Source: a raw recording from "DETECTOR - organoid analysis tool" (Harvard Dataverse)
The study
The authors tested prime editing of disease-causing CFTR mutations in cells from people with cystic fibrosis. DETECTOR is their machine-learning tool for analysing organoid responses in time-lapse images.

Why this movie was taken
It is one of three complete example series (positions s09, s10, s11) deposited with the tool, and was not picked for what it shows. It films living human organoids from donor line 426-CF, CFTR mutation L227R, experiment 151, in a forskolin assay of CFTR channel function; intestinal or rectal origin is inferred, not stated. Forskolin raises cAMP, which opens functional CFTR channels. Whether this well was edited, given CFTR modulators or was a control is not recorded. Greyscale low-magnification brightfield, no fluorescent marker, single panel, 512 x 512 pixels; pixel size unknown. There are 13 frames, 10 min apart, 0 to 120 min, with forskolin (dose unknown) added at about 0 min; times come from the README and assay scheme, not from frame timestamps. One fixed linear contrast was used, without registration or illumination correction. There is one image per time point, and some organoids are out of focus.

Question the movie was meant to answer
How, if at all, do the organoids in this well respond over 2 h after forskolin?

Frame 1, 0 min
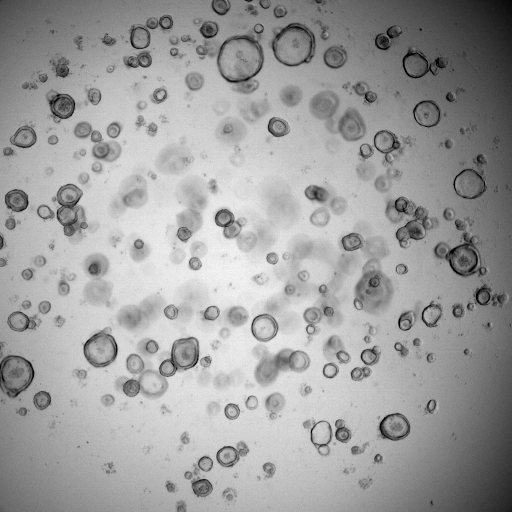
Each organoid is a closed, single-layered epithelium around a fluid-filled lumen, growing in a matrix. If these are intestinal or rectal, as inferred, the apical membrane, where CFTR works, faces inward. Forskolin activates adenylyl cyclase, cAMP rises, and PKA phosphorylates CFTR. Where functional channels are present, chloride and bicarbonate leave through the apical membrane, sodium and water follow, and the trapped fluid stretches the wall. Swelling over the next two hours therefore reads out CFTR at the cell surface. L227R is thought to disrupt CFTR folding and delivery to the membrane, so uncorrected organoids should swell little.

At this baseline the epithelia are mostly intact but very uneven. Several large cysts already have wide lumens and thin, smooth walls, while many small organoids keep a thick wall around a narrow lumen. Some lumens hold dark material, probably shed dead cells and mucus, and granular clumps between organoids look like debris or failed structures.

The open lumens show that fluid has accumulated before any response could develop. That might reflect residual or restored CFTR activity, but other transport, growth history or culture medium could also do it. Size now is not evidence of correction; each organoid's change from here is.

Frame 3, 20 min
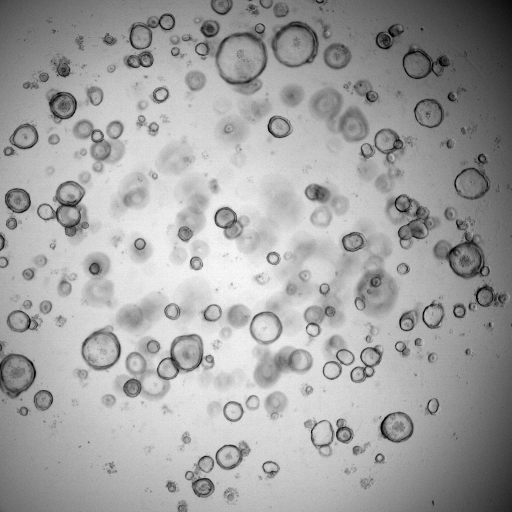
Many organoids are now secreting fluid into their lumens, and the trapped fluid is stretching the epithelium. Swelling is already visible at 10 min and continues to 20 min. One smooth cyst in the lower centre widens by about 18% in diameter, roughly 65% more volume if it is spherical. Several smaller organoids round up as their lumens open and their walls thin; a compact one near the lower edge opens a clear lumen within 10 min, with its wall dented where it meets attached debris. Cell division is too slow to explain this, and debris clumps beside them do not enlarge, which argues against a change in magnification or focus.

The timing fits cAMP and PKA opening CFTR already at the apical membrane. If L227R were uncorrected, little swelling would be expected, so some functional CFTR is probably present, but editing, modulators and residual activity cannot be separated here, nor CFTR-independent secretion excluded without a control.

The response is uneven: some thick-walled organoids and one thin-walled cyst barely change. Channel number, wall stiffness or leakiness might differ between them.

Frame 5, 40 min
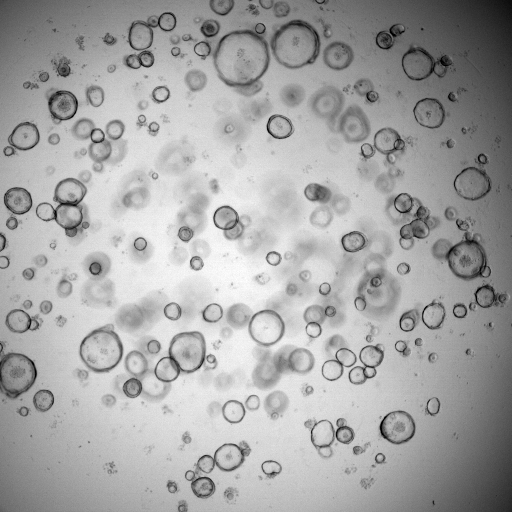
The responding epithelia are still pumping fluid inward, and the fluid gain continues through both 10 min steps without a plateau. The smooth cyst in the lower centre widens by another 10-11%, or about 35% more volume if spherical. That is a smaller relative gain than in the first 20 min, but the absolute volume added is only slightly less, so its net fluid entry has hardly slowed: the same inflow stretches a larger sphere less. The largest cysts gain about 5-10% in diameter, perhaps for the same reason.

Too little time has passed for division to supply the extra wall, so existing cells must be flattening, as the thinning wall of a mid-field organoid suggests. No clear rupture or collapse is visible, so the junctions are probably holding the fluid in. Sustained swelling implies that the secretory drive persists, though it still cannot identify what makes it possible. The response stays uneven: a few dark, thick-walled organoids grow by only a few per cent and one small oval cyst hardly at all, yet another small oval cyst widens by about 14%, so small size or oval shape does not mark a non-responder.

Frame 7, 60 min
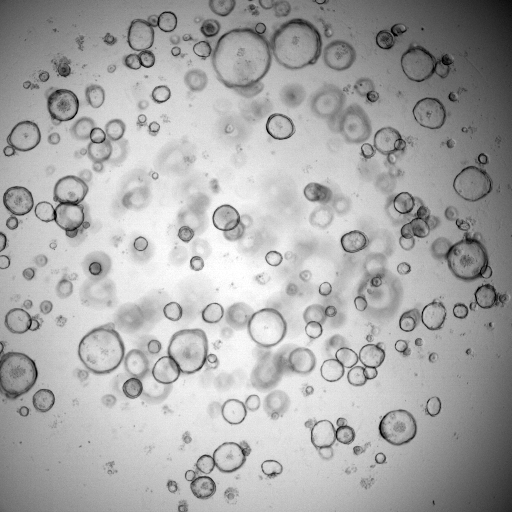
The responding organoids are still filling at 60 min, but net fluid gain may be starting to ease in some. The smooth lower-centre cyst widens by about 8%, or roughly 25% more volume if spherical, shared about equally between the two 10 min steps. Its added volume is slightly below that of each earlier 20 min interval, though the difference is close to measurement error. A larger cyst to its left widens steadily by about 6-7%, its volume gain also only a little lower than before. Rising wall tension, back-leak through junctions or a weakening cAMP drive could each slow net entry; diameter alone cannot separate them.

No clear collapse appears, so the epithelia are still containing the fluid as they stretch. The dented cyst near the lower edge is a responder: it had opened to about 1.5 times its starting diameter by 40 min and now adds only about 4%, its fold still held where debris is attached. Several dark, thick-walled organoids are slow rather than silent, having widened by about 10-16% in an hour as their lumens open. A few small ones have not changed at all, which argues against a mere short delay and favours low secretion, leakiness or stiff walls in those.

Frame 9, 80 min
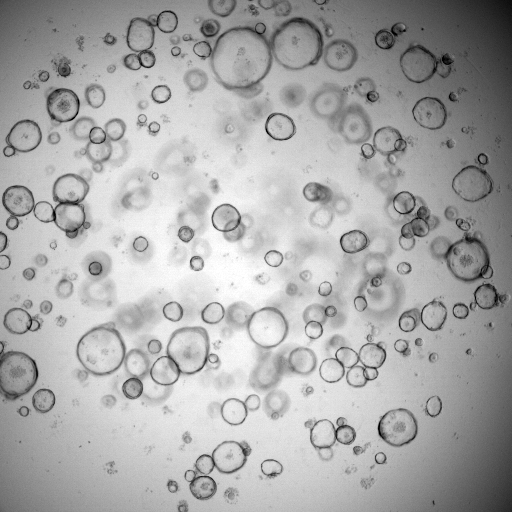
The responding epithelia are still gaining fluid at 80 min, and the possible slowing noted at 60 min is not becoming a plateau. The smooth lower-centre cyst widens by about 6%, or roughly 20% more volume if spherical, so the volume it adds is close to that of the previous interval. The larger cyst to its left gains about 6% in diameter over both 10 min steps, and the largest cyst of all about 5%. Net secretion therefore still exceeds any leak, which suggests that cAMP-driven transport has not run down and the junctions are holding; I see no clear collapse among the focused cysts.

The dented cyst, which opened strongly in the first 40 min, now widens by only about 3% and keeps its fold. An early responder that stalls while its neighbours keep filling has probably reached a balance between secretion and leak, or met a stiff patch of wall where debris is attached. Several dark, thick-walled organoids continue to creep outward by 1-5%, and a few small ones remain unchanged, still consistent with low secretion, leakiness or stiff walls.

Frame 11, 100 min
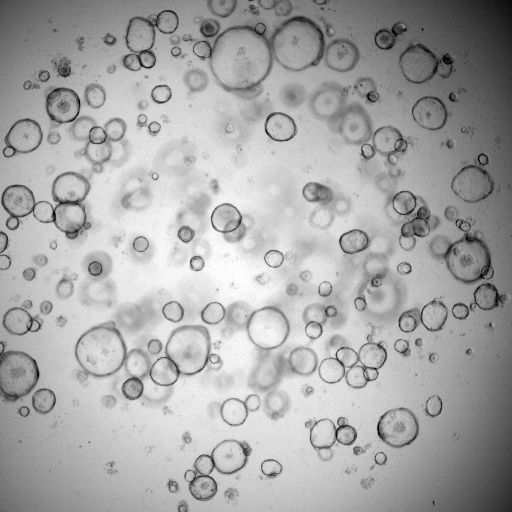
The responding epithelia are mostly still taking in fluid at 100 min, but some have stopped. The smooth lower-centre cyst widens by about 5%, or roughly 15% more volume if spherical, in small gains across both 10 min steps. The larger cysts to its left gain a similar fraction, and the largest cyst about 3%.

Compounding the earlier intervals, the smooth cyst now holds almost four times its starting volume. A fixed set of cells and channels should add about the same volume each interval; its increments have shrunk only slightly since the start, so its net entry is nearly constant. By contrast, a clear cyst wedged against one of the large ones, which had widened about 1.7-fold by 80 min, stops and slips back by 1-2%, and another small clear cyst nearby stalls at about 1.7-fold. The dented cyst also stops growing and keeps its fold. In these epithelia leak through stretched junctions, or wall and matrix resistance, may now match secretion; fading transport is possible too, but large neighbours under the same forskolin keep filling.

No sudden collapse shows. A few small dark organoids remain unchanged while other dark, thick-walled ones still widen slowly.

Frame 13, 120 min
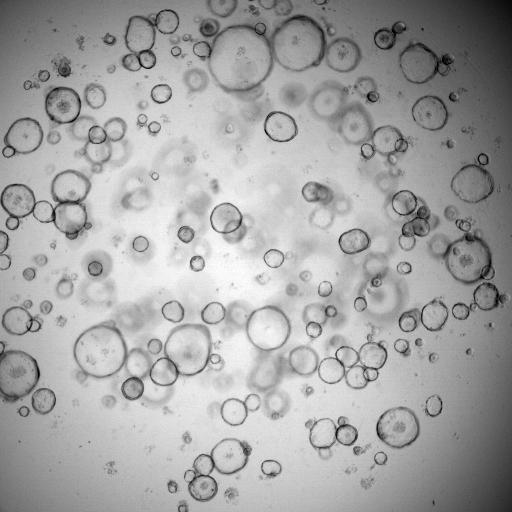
Most responding epithelia are still filling at 120 min, but a few now lose fluid. The smooth lower-centre cyst widens by 4-5%, or roughly 13-15% more volume if spherical, split across both 10 min steps, and its added volume is close to that of the last interval. The large cyst to its left gains about 4%, and the largest about 3%. The smooth cyst now holds roughly four and a half times its starting volume, so its wall covers about 2.7 times the area, probably mainly by cell flattening.

The barrier does not hold everywhere. A very small clear cyst suddenly shrinks between 100 and 110 min, losing about a quarter of its diameter, or roughly half its volume, and stays small with a thicker-looking wall. Another small clear cyst shrinks by about 9% between 110 and 120 min as its smooth wall turns wrinkled. The dented cyst slips back by about 3%. Fast shrinkage beside neighbours that keep swelling points to local leaks or small ruptures rather than loss of the forskolin signal, though no tear is visible.

A few small dark organoids remain unchanged. The well therefore responds strongly but unevenly, more than uncorrected L227R would predict. CFTR-dependent secretion is likely, but without controls neither CFTR dependence nor editing, modulators or residual function can be established.

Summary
Each organoid is a sealed epithelium around a lumen. Forskolin raises cAMP, PKA opens any functional apical CFTR, chloride and bicarbonate enter the lumen, and water follows. Trapped fluid then stretches the wall, so swelling reports net secretion minus leak.

At 0 min the epithelia already varied from thin-walled cysts to small, thick-walled organoids. Swelling was visible by 10 min and clear by 40 min, as lumens opened and walls thinned. The smooth lower-centre cyst grew about 1.3-fold in diameter by 40 min, 1.4-fold by 60 min and 1.6-fold by 120 min, or roughly 4.4-fold in volume if spherical. Its absolute volume gain per 20 min fell only slightly over the first 40-60 min and then stayed nearly constant. Cell flattening probably supplied most of the extra wall area. Many dark, thick-walled organoids were slow responders, widening by about 10-40% over two hours; a few small ones did not change. Some smaller cysts levelled off after 80 min, and a few shrank by 120 min, two of them abruptly, so most but not all epithelia kept their fluid in.

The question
Most in-focus organoids swell within 10-40 min and many keep filling to 120 min, though unevenly. The movie answers the descriptive question clearly: compare 0 with 40 min for onset, 60 with 120 min for persistence, 100 with 120 min for late shrinkage, and the unchanged small organoids and debris throughout for evidence against a magnification artefact.

It answers the cause only partly. The speed and strength suggest CFTR-dependent secretion, more than expected from uncorrected L227R alone. The two sister wells (s09, s11) also swell, so neither serves as a non-responding control. Without treatment records, the donor's second allele, an untreated well or a CFTR inhibitor, I cannot separate editing, modulators, residual function or CFTR-independent secretion. The blurred organoids cannot be scored reliably.

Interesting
1. Some epithelia fail late while neighbours keep filling. A very small clear cyst loses roughly half its volume between 100 and 110 min, and another shrinks and wrinkles between 110 and 120 min (fairly confident of the shrinkage). The dented cyst near the lower edge opens early, reaches about 1.6 times its starting diameter by 80-90 min, then slips back by about 5%. In s09 a larger cyst collapses in the last 10 min. Local leaks or small ruptures are the likeliest cause (moderate confidence); faster imaging with luminal dextran would test this.

2. A dark, thick-walled organoid near the centre becomes a clear, thin-walled cyst, widening about 1.7-fold, while similar-looking neighbours widen by only about 17-31%. Starting wall thickness therefore does not dictate response (fairly confident). Mosaic correction or differing cell composition might explain it: in lung organoids, swelling rises with the fraction of CFTR-competent cells (PMC13763470). Single-organoid genotyping and CFTR staining after imaging would test both.

3. In a large cyst with dark contents, the luminal clump stays compact while the cyst reaches roughly three times its starting volume. Cohesive mucus or shed cells could resist dispersal by new fluid (moderately confident that it persists, unsure what it is). Mucin and viability stains, with and without bicarbonate, would test this.

